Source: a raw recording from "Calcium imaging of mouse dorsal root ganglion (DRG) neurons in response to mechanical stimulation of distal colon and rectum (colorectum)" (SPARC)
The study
The authors remove the mouse colorectum with its nerves and attached T12 to S1 DRGs, keep them alive in warm Krebs solution, and apply mechanical stimuli (distension, mucosal shear) and then chemicals to the colorectum, to characterize colorectal sensory neurons and locate them in the ganglia.

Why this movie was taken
It is one of many recordings across ganglia, mice and stimuli. It films the T12 DRG of mouse 20200129 (female, 15.5 weeks, saline group). The stimulus, read from the file name, is probably graded distension (steps from 15 to 60 mmHg); onset times are not recorded. VGLUT2 sensory neurons express GCaMP6f (brighter when calcium rises). Only a small share of a ganglion's neurons serve the colon. Widefield. Top: fluorescence as deposited, reduced in size. Bottom: same field, aligned, each spot's rise over baseline relative to its surroundings (black none, white 6%), lightly smoothed; it hides field-wide changes, and focus shifts, movement, debris or dust can light it up. 175 frames over about 35 s (timing inferred from this mouse's other recordings), one kept in 12, so brief events can be missed. Scale unknown.

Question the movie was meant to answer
Does calcium change in any neurons of this ganglion during the recording, and if so where and when?

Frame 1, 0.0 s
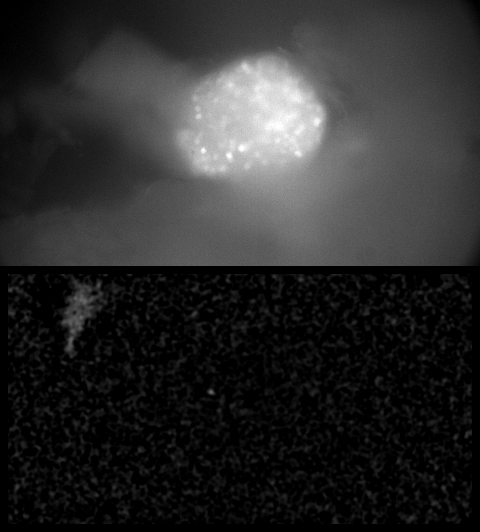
The T12 dorsal root ganglion holds the cell bodies of sensory neurons, each sending one axon branch to the periphery and another to the spinal cord. In colonic afferents, stretch of the gut wall opens mechanically gated channels at the endings. The resulting spikes travel along the axon and can invade the soma, where voltage-gated channels admit calcium and GCaMP6f brightens; pumps then clear the calcium over roughly a second or more. The probable graded distension asks which of these somata respond, and only a few are expected to, since most T12 neurons serve skin, muscle or other viscera.

At the start the ganglion appears largely quiet. Its packed VGLUT2 neurons glow above the dim surrounding tissue, and a few somata near the margin stand out, but steady brightness can reflect more GCaMP6f, higher resting calcium or better focus, so it does not show firing. In the change map, one soma-sized spot inside the ganglion, toward the side facing the paler tissue strand, is weakly above baseline. It may be a neuron with slightly raised calcium, perhaps spontaneously active, though a small focus shift could do the same. The broad patch lies outside the ganglion, where no somata are resolved, so it is probably tissue movement or drifting out-of-focus light.

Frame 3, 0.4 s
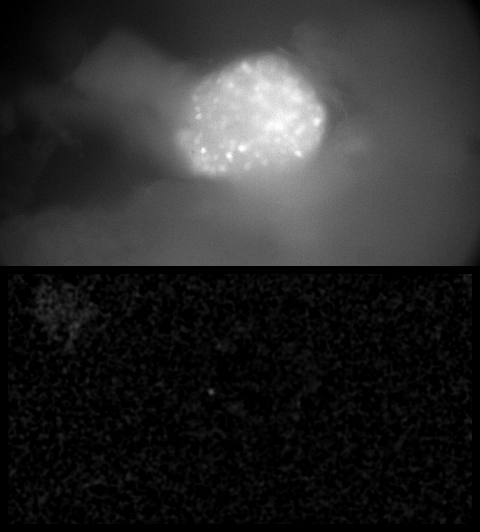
The ganglion stays almost entirely quiet, with no further soma rising clearly above the map's flicker, so there is no sign yet of a group of afferents responding to the colon. The one weak spot near the strand-facing edge holds its place and stays soma-sized through all 0.4 s, which makes random noise unlikely and favours a single neuron with slightly raised calcium. It neither climbs nor clearly decays. That would fit a neuron that fired before the recording began and is still clearing calcium, or one firing slowly on its own, but a small lasting focus offset would also look steady. A distinct rise or fall later would help separate these.

The broad patch outside the ganglion fades and spreads away from it. This drifting, changing outline supports the earlier reading of moving tissue or out-of-focus light, because calcium in a soma would stay confined to that cell.

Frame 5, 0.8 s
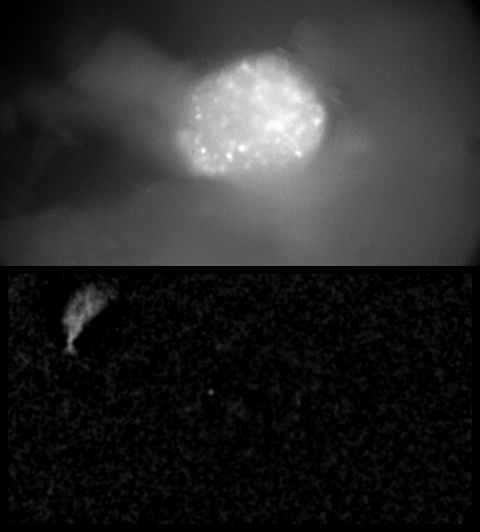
The ganglion's neurons remain quiet, with no soma showing a clear calcium rise and no sign of a stretch-driven response. The weak spot near the strand-facing edge keeps its size, place and strength through 0.8 s. A transient fading at GCaMP6f's own speed should have weakened by now, so slow clearance, steady low-rate firing or a small focus offset are the better explanations.

The strongest change lies outside the ganglion. The broad patch gathers by 0.6 s into a tapered band that brightens slightly by 0.8 s. This revises the earlier impression that it was simply fading away. The band lies in the dark bath just beyond the blunt far end of the paler strand, and the strand's own outline stays where it was. Faint, loose tissue swaying there out of focus is therefore likelier than movement of the strand itself. Axonal calcium is less likely still, since nothing runs along the strand toward the ganglion. What moves the loose tissue, whether bath flow or the gut, cannot be told here.

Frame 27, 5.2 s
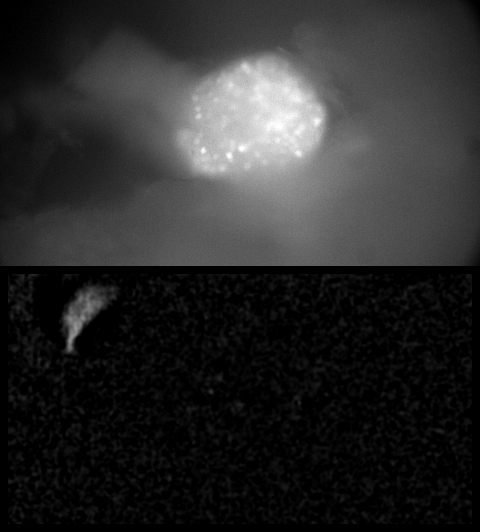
The ganglion still gives no sign of a distension response, but one neuron near the strand-facing edge has probably begun to fire in separate brief bouts. A second soma-sized spot, just beside the one followed since the start, appears by 2.4 s, peaks near 3.2 s, fades by 3.8 s, returns near 4.4 s and is fading again at 5.2 s. Each rise is about 4%, within reach of a single spike or a few: in other work from mouse colorectal ganglia, one spike usually raises somatic GCaMP6f by more than 3% and the signal recovers over one to two seconds [PMC6513768].

The first spot persists throughout while declining slowly and unevenly, and is weak at 5.2 s. It may be a neuron whose firing is becoming sparser as pumps return its calcium toward rest, though a slow change in focus would look similar.

The loose tissue beside the strand also brightens near 4.4 s. Shared movement is a poor explanation for the second spot, because its first rise and fall came with little change there, and the ganglion itself does not visibly shift.

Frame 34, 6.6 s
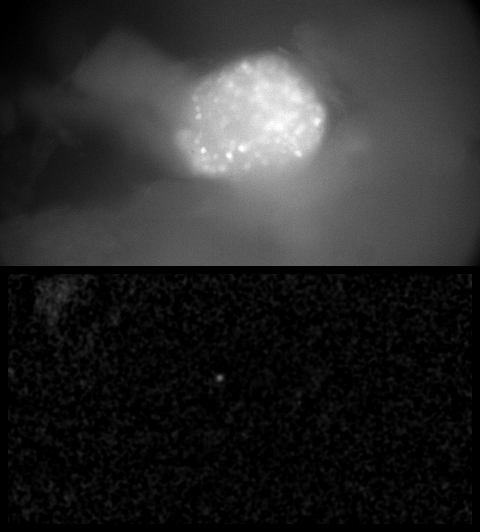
One neuron near the strand-facing edge is very probably firing repeatedly, and its calcium now starts to build. The second spot, dim at 5.2 s, returns by 5.6 s, peaks near 5.8 s, sags a little and then brightens sharply to its strongest yet at 6.6 s. This third rise follows the ones near 3.2 and 4.4 s by a similar interval, a little over a second. The cell no longer recovers fully between them, as expected when each new spike or short burst arrives before pumps have cleared the last. In other work on such ganglia, GCaMP6f transients begin to sum above about 0.5 spikes per second [PMC6513768].

The first spot lingers faintly to 6.4 s and is nearly lost in the flicker at 6.6 s, so its calcium, if it was raised, is close to rest for the moment.

The signal beside the strand's far end holds to 6.2 s, then largely collapses within about 0.4 s. The second spot climbs as that signal falls, so the two do not simply rise together. No other somata join, so a distension response cannot be claimed.

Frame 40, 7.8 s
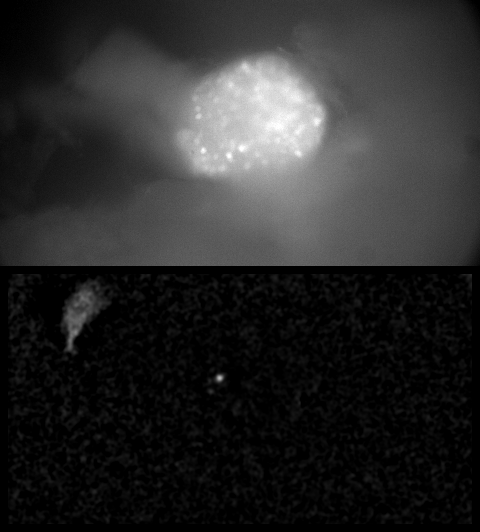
One neuron near the strand-facing edge keeps adding calcium in steps, which strengthens the case for repeated firing. Its signal climbs to a fourth peak near 7.0 s, sags by 7.4 s and is rising again, to a new high, at 7.8 s. Peaks a little over a second apart, each starting before the last has cleared, are what single spikes or short bursts would produce as their calcium sums. A lasting focus offset would give a level signal instead.

The signal beside the strand's far end stays diffuse until about 7.4 s, then sharpens into a tapered band by 7.6 s and strengthens at 7.8 s. The neuron's latest climb happens to coincide with that, but its 7.0 s peak came while the band was absent, so the loose tissue there is unlikely to drive it.

A weaker neighbour, the first spot, returns from 6.8 s, is clearest near 7.2 s and then weakens, so my suggestion that its calcium had settled near rest was premature. The rest of the ganglion stays quiet. One or two repetitively firing cells could be colonic afferents or spontaneously active neurons; without the stimulus time, these cannot be separated.

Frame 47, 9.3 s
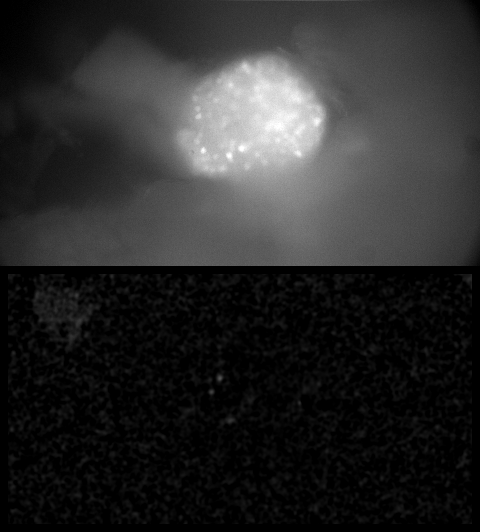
The neuron near the strand-facing edge reaches its highest calcium so far and then probably clears it as firing stops. Its GCaMP6f signal climbs to about 9% near 8.2 s, a little over a second after the previous peak, then falls steadily and is weak at 9.3 s. A decline spread over about a second is what pumps and GCaMP6f's own decay would give after a last spike or burst.

The signal beside the strand's far end also strengthens to 8.2–8.4 s and turns diffuse by 9.1 s. That match looks like coincidence: earlier peaks of this neuron came with the band present and with it absent, and its weaker neighbour keeps roughly its level throughout, which a focus shift across this part of the ganglion should not allow.

A faint spot by a bright soma nearer the ganglion's margin emerges by about 9.1 s and is clearer at 9.3 s, too briefly to judge yet. Activity remains confined to a few single cells, so no distension response is established.

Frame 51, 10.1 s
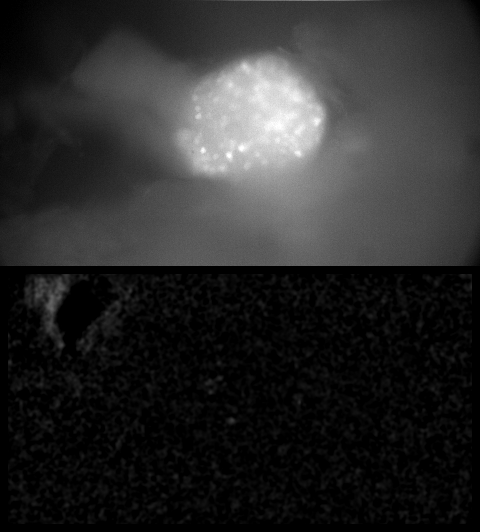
The two neurons near the strand-facing edge are probably close to resting calcium. Both are still compact at 9.5 s, dim by 9.7 s, and are only a faint smear at 9.9 to 10.1 s. The dimming starts before the loose tissue beside the strand jumps, which fits pumps clearing calcium after firing slows.

A third candidate is the bright soma nearer the margin. I dismissed its signal as too brief, but it stays in place from 9.3 s, is clearest near 9.5 to 9.7 s and is weaker by 10.1 s. A rise of nearly 3% that fades like this could be a small transient from one or a few spikes, although a slight shift of such a bright cell would also leave a spot.

Between 9.7 and 9.9 s, a patch beside the strand's far end drops below its surroundings, flanked by brighter margins. This paired loss and gain points to displacement of faint tissue rather than calcium, while the strand and ganglion hold their places. No group of neurons responds, so distension-driven firing is still not established.

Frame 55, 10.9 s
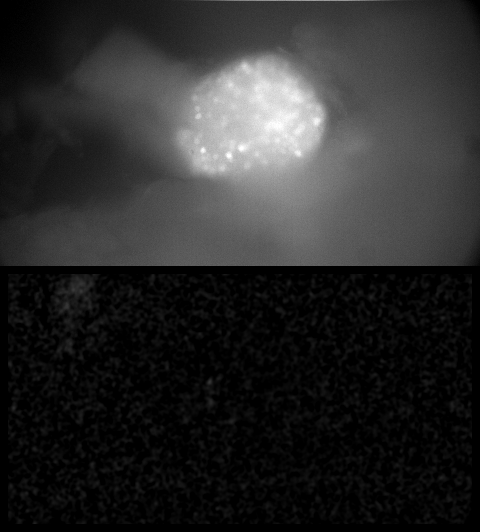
Another neuron near the strand-facing edge probably fires once or a few times, while the rest of the ganglion stays quiet. A compact spot, absent at 10.1 s, appears by 10.3 s, several soma widths along that edge from the main neuron of the earlier bout. It holds through 10.5 and 10.7 s and is fading at 10.9 s. A quick rise of nearly 3% followed by a slower fall fits a single-spike-sized transient cleared by pumps, though one such event in one cell is only weak evidence. A second faint spot, where the smear was, persists throughout, perhaps residual calcium in the earlier neurons.

The bright soma nearer the margin fades by 10.5 to 10.7 s. Its signal thus lasted between one and two seconds, as a small GCaMP6f transient might.

Beside the strand's far end the dark gap stays open to 10.5 s, then fills within about 0.4 s as the loose tissue swings back. The new spot arose, and the marginal soma began fading, before this return, so it did not cause either. Scattered weak signals are not a distension response.

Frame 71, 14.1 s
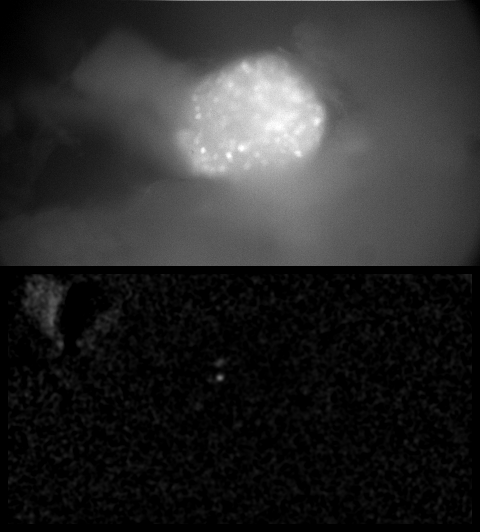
The strand-edge neuron that fired from about 3 to 8 s is probably firing again after a quiet spell. The weak signals of 10.9 s fade by about 11.5 s, and no soma stands clearly above the flicker from 11.9 to 13.1 s. A compact spot then returns at that neuron's position, rising out of the flicker in about 0.4 s by 13.5 to 13.7 s, peaking near 13.9 s at about 5% and already easing at 14.1 s. The quick rise and early turn fit a few closely spaced spikes rather than sustained firing.

A fainter neighbour, two to three soma widths farther along the edge, brightens more slowly and is still rising at 14.1 s. It could share the first cell's input or fire independently.

Beside the strand's far end the loose tissue swings between a diffuse and a banded outline, then leaves a dark gap with brighter margins by 14.1 s. The main neuron was already near its peak before that gap opened, and a similar gap near 10 s lit no such pair, which favours calcium. The rest of the ganglion stays quiet, so a link to distension is still unproven.

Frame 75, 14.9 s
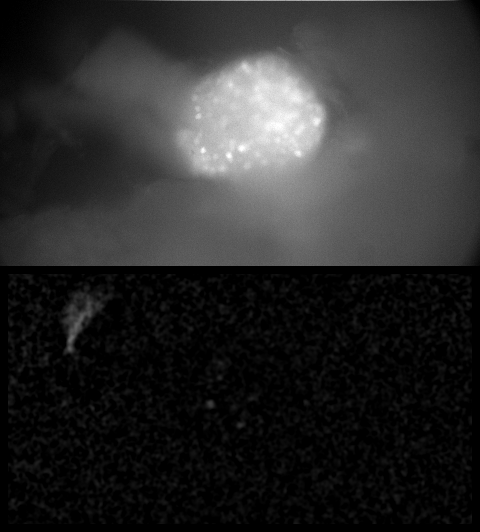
Firing near the strand-facing edge passes from one neuron to others rather than spreading as a group. The main neuron, which peaked near 13.9 s, dims steadily and is barely above the flicker at 14.9 s, as after a short burst. Its neighbour peaks about half a second later and matches it by 14.5 s, so light scattered from the main cell is unlikely and a second soma more probable.

Deeper toward the margin with the bright somata, a third neuron appears by 14.5 s, peaks at 14.7 s and is fading by 14.9 s. It lies where the brief spot of 10.5 s was, and the rise is again about 3% and quick. A repeat in the same place makes a cell giving isolated spikes, or very short bursts, the best reading.

Two other signals are only starting. One by the bright marginal somata has been growing slowly since 13.5 s, and a soma on the side of the ganglion opposite the strand just clears the flicker at 14.9 s. Neither can be judged yet.

The dark gap beside the strand is unchanged at 14.3 s, when the main neuron has already dimmed, so calcium clearance is likelier there. Staggered single cells still do not establish a distension response.

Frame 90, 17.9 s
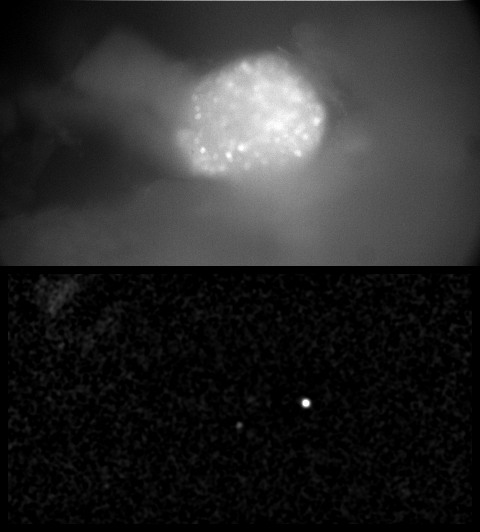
One neuron on the side of the ganglion opposite the strand is now very probably firing repeatedly, giving the clearest calcium signal so far. Its soma clears the flicker at 14.9 s, holds a first step of about 5% from 15.5 to 16.1 s, then brightens steeply. Its centre reaches the map's 6% ceiling by 17.1 s, while in the fluorescence itself the cell is about 16% up at 17.9 s and still climbing. Growth over some three seconds means that successive spikes admit calcium faster than pumps remove it.

The signal beside the strand's far end strengthens, fades, returns and nearly vanishes by 17.9 s while this neuron only rises, so movement is an unlikely cause. The cell active at 14.7 s is nearly gone by 15.7 s, as after one brief discharge.

The faint spot by the bright marginal somata, which was too weak to judge, stays raised, sags near 16.9 s and peaks at about 5% near 17.7 s. Steady low-rate firing for several seconds is therefore likely there too.

Sustained firing would suit a distension-sensitive afferent, but spontaneous firing remains possible without the stimulus time.

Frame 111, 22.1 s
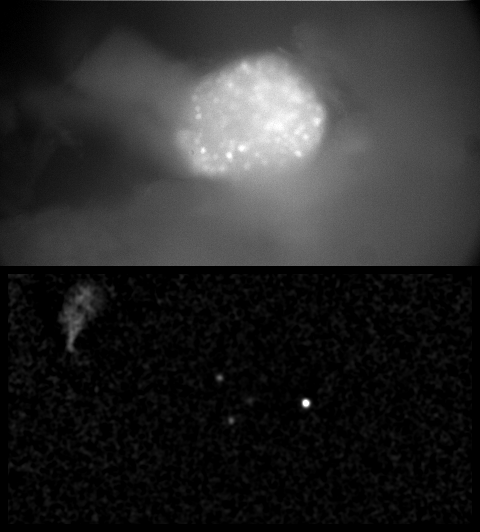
The neuron on the side opposite the strand keeps firing, but its calcium has stopped rising. The map stays at its ceiling, yet the cell's fluorescence peaks near 19 s at about 18% above baseline and stays near 17% to 22.1 s. That is far longer than one spike's calcium would last, so continuing spikes must be roughly matching what pumps remove. The loose tissue beside the strand opens a dark gap by 18.5 s, closes it around 21 s and forms a tapered band by 21.3 s without visibly altering this soma.

Nearer the strand, several cells are active in their own rhythms. The neuron that pulsed near 10.5 and 14.7 s does so again at 18.7 and 20.9 s, each time recovering within about a second. The strand-edge neuron of the earlier bouts starts a third from 20.1 s, with peaks near 20.9 and 22.1 s, again a little over a second apart. The bright marginal soma begins a slow rise from about 20.3 s, and the spot beside it, lost by 18.5 s, briefly recurs.

Several cells being active near 21 s could reflect shared input from the gut, but their different onsets and shapes fit independent firing as well.

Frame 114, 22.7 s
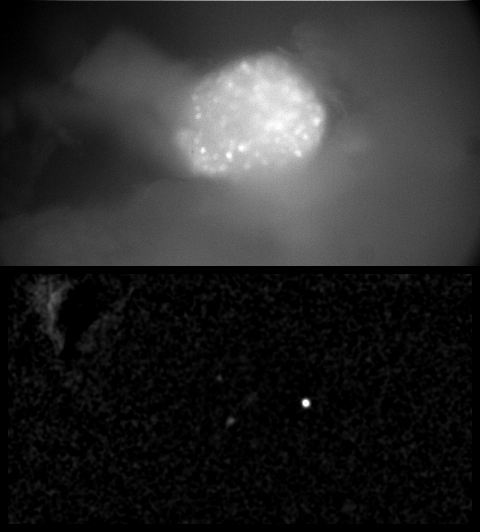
The neuron on the side opposite the strand probably keeps firing: its soma stays compact and at the map's ceiling, and its fluorescence is still 16 to 17% above baseline at 22.7 s. The tapered band beside the strand weakens by 22.5 s and opens into a dark gap by 22.7 s, yet this soma does not follow, so calcium remains the best explanation.

The active cells nearer the strand part ways, which argues against a response shared by all of them. The strand-edge neuron dims steadily from 22.3 s and is weak at 22.7 s, as pumps would produce after the last spikes of a bout. The soma near the bright margin keeps its level, although its spot looks slightly stretched. A diffuse patch deeper in the ganglion is only a faint smear, with no soma outline, and is as likely to be out-of-focus light as calcium.

Shared gut input is not needed to explain cells that start and stop separately, but it cannot be excluded for any one of them.

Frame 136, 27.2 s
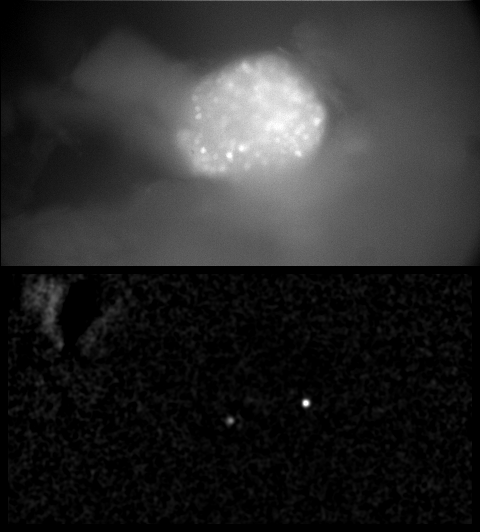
Two neurons now hold raised calcium. The one on the side opposite the strand stays at the map's ceiling, but its fluorescence slips from about 16% above baseline to between 12 and 13% at 27.2 s. Firing probably continues, at a gradually falling rate, since clearance alone would have emptied the cell in a second or two.

The second is the bright soma near the margin, the same one that gave a small transient near 9.5 s. It climbs quickly from 22.9 s, peaks near 24.6 s at about 7% and then eases slowly. A rise over two seconds followed by a long sag fits a run of repeated spikes that slowly thins out. The dark gap beside the strand closes and reopens between 26.2 and 27.2 s without visibly changing either soma.

Two other signals are brief. The pulsing neuron nearer the strand discharges again at 23.5 s. A soma beside the marginal one jumps from nothing to about 6% within a single sample at 24.9 s and decays over about a second, the shape expected of one spike or a very tight burst.

Without the stimulus time, the two sustained cells still cannot be tied to distension.

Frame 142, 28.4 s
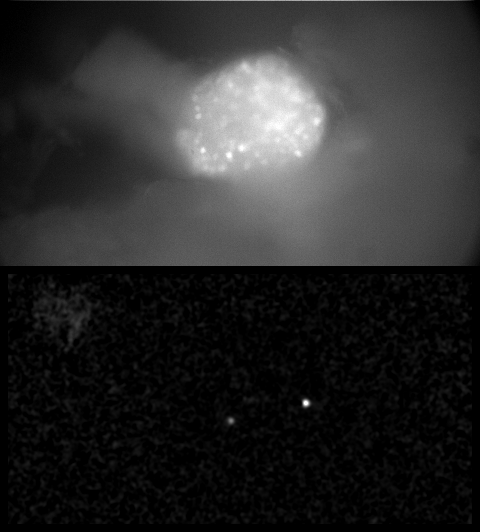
The same two neurons keep their calcium raised, and no others join them, but both are slowly losing it. The soma on the side opposite the strand is still at the map's ceiling at 28.4 s, more than ten seconds after reaching it, while its fluorescence eases from between 12 and 13% to about 11% above baseline. Ongoing spikes most likely still replace much, but no longer all, of what the pumps remove. The bright marginal soma also weakens slightly. Its smaller rise would fit slower firing, although less calcium entry per spike or denser GCaMP6f at rest could also reduce the relative change.

The dark gap beside the strand fills between 27.4 and 27.6 s and becomes a diffuse patch by 28.4 s, yet neither soma follows, which further weakens movement as the cause.

A gentle decline under continued activity is what adaptation would look like: an afferent slowing under held pressure and a spontaneously firing neuron running down are both compatible with it.

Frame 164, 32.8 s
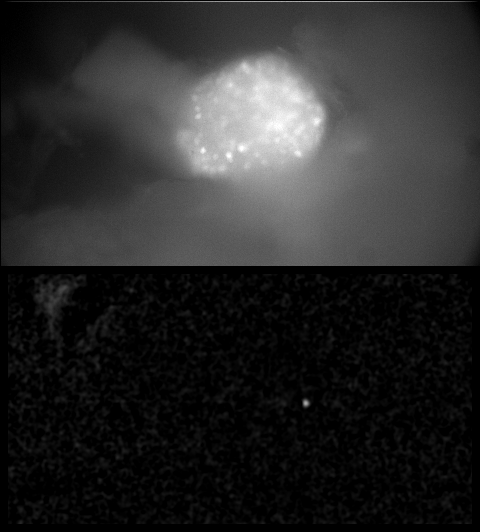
Both sustained neurons go on losing calcium as their firing slows. The bright marginal soma, already easing, dims from 28.6 s, is barely above the flicker by 31.4 s and is lost by about 32.8 s. The neuron on the side opposite the strand drops below the map's ceiling near 29.8 s and falls from about 11% to 7% above baseline at 32.8 s. Its decline stalls between 31.4 and 32.0 s before resuming. Such a slow, interrupted fall is far longer than the clearance expected after an abrupt stop, so spikes probably became sparser, with a few late ones causing the stall.

The loose tissue beside the strand swings between a diffuse patch and a gap while neither soma follows it, which argues against that movement as the cause.

A faint spot nearer the strand from 29.0 to 30.0 s lies where the strand-edge neuron's companion was active near 14.3 s. This time the companion brightens without its neighbour, so the two can probably fire independently.

The two declines began seconds apart and run at different speeds. That fits adaptation of separate cells at least as well as a single release of pressure.

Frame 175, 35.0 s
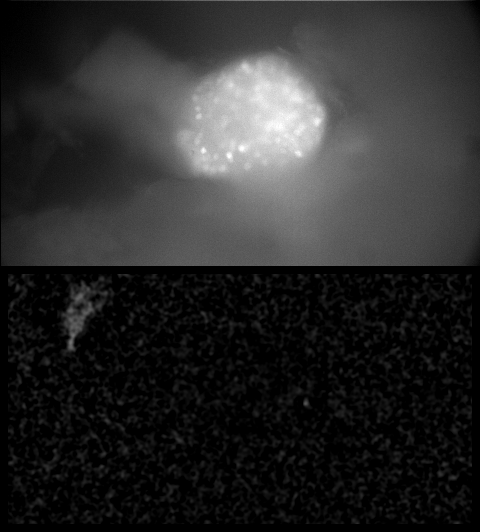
The neuron on the side opposite the strand is still clearing calcium at the end, after twenty seconds of raised signal. Its fluorescence falls from about 7% to just over 4% above baseline, roughly a quarter of its peak, so it has not reached rest. In the change map it looks only just above the flicker at 35.0 s partly because the flicker itself is stronger there. The tail is much longer than GCaMP6f's recovery after single spikes, so sparse late firing probably slows it; calcium released slowly from mitochondria or other stores is a further possibility that nothing here tests.

Beside the strand the gap opens, fills and reopens within about a second, then a tapered band forms at 35.0 s. The soma follows none of these swings, which favours calcium over movement. No other soma responds.

The recording therefore holds one strongly active neuron, a weaker marginal one, a strand-edge neuron that fired in bouts and a few cells with brief transients. Their separate onsets, shapes and declines give no common time that could mark a pressure step, so none can be assigned to the colon from this movie alone.

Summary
T12 sensory neurons carry spikes from peripheral endings to the spinal cord. When spikes invade the soma, calcium enters through voltage-gated channels and GCaMP6f brightens until pumps clear it. Most somata stayed quiet, but a handful changed at separate times. Near the strand-facing edge, a weak signal present from the start declined over about fifteen seconds. Its neighbour fired in three bouts: peaks a little over a second apart that summed to about 9% at 8.2 s, a short burst near 13.9 s, and another bout from 20 to 23 s. A further cell nearby gave five brief pulses of about 3%, at 10.5, 14.7, 18.7, 20.9 and 23.5 s. On the side opposite the strand, one neuron rose from 14.9 s, peaked near 19 s at about 18%, declined slowly from about 22 s and was still about 4% up at 35 s. A bright marginal soma gave a small transient near 9.5 s, then a larger rise from about 20 s, peaking near 24.6 s and gone by about 33 s. Two neighbours beside it were briefly active, near 15–18 s and at 25 s. Faint loose tissue beside the strand swayed throughout, but the strand and ganglion stayed in place.

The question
Yes, calcium very probably changed in several neurons, and the movie shows where and when. The strongest lies opposite the strand: it is absent at 14.1 s, saturated in the map at 22.7 s, and weak but still raised at 35.0 s. The strand-edge neuron (6.6 and 14.1 s) and the marginal soma (27.2 s) are also convincing, because they rise well above the fluctuation of quiet bright somata. In a shear recording at the same depth the loose tissue sways even more while these cells stay flat. The 3% pulses are individually weak but recur in one place. None can be assigned to distension. Onset times are missing, the cells did not respond together, and some are also active in recordings with shear: the strand-edge pair in one and the marginal soma in another. The opposite-side neuron was clearly active only here among six recordings of this ganglion, but the other two distension recordings used other depths.

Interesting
1. One neuron near the strand gives isolated 3% pulses, here two to four seconds apart, and similar pulses appear at its position in five other recordings of this ganglion, under both distension and shear. In other work a single spike raises somatic GCaMP6f by about this much [PMC6513768], so it is probably a spontaneously active cell. I am fairly confident of the recurrence, less so that each pulse is one spike. Recording without any stimulus, then blocking conduction in the peripheral nerve, would show whether the spikes start in the gut or in the ganglion.

2. The opposite-side neuron peaks about four seconds after onset and then declines. In earlier work, graded distension used rising five-second pressure steps [PMC6513768]. If that was done here, a cell that simply followed pressure should have kept climbing, so this one would have to adapt, saturate its sensor or be driven by something else. That is a guess. Synchronised pressure records and repeats at the same depth would test it.

3. Two nearby strand-edge somata overlapped near 14 s. Satellite-glia gap junctions can raise coupling in sensory ganglia after colonic inflammation [PMC4602093], but each of these cells also fired without the other, so tight coupling is unlikely in this saline-group mouse. Chance or shared input is simpler; a gap-junction blocker would help decide.

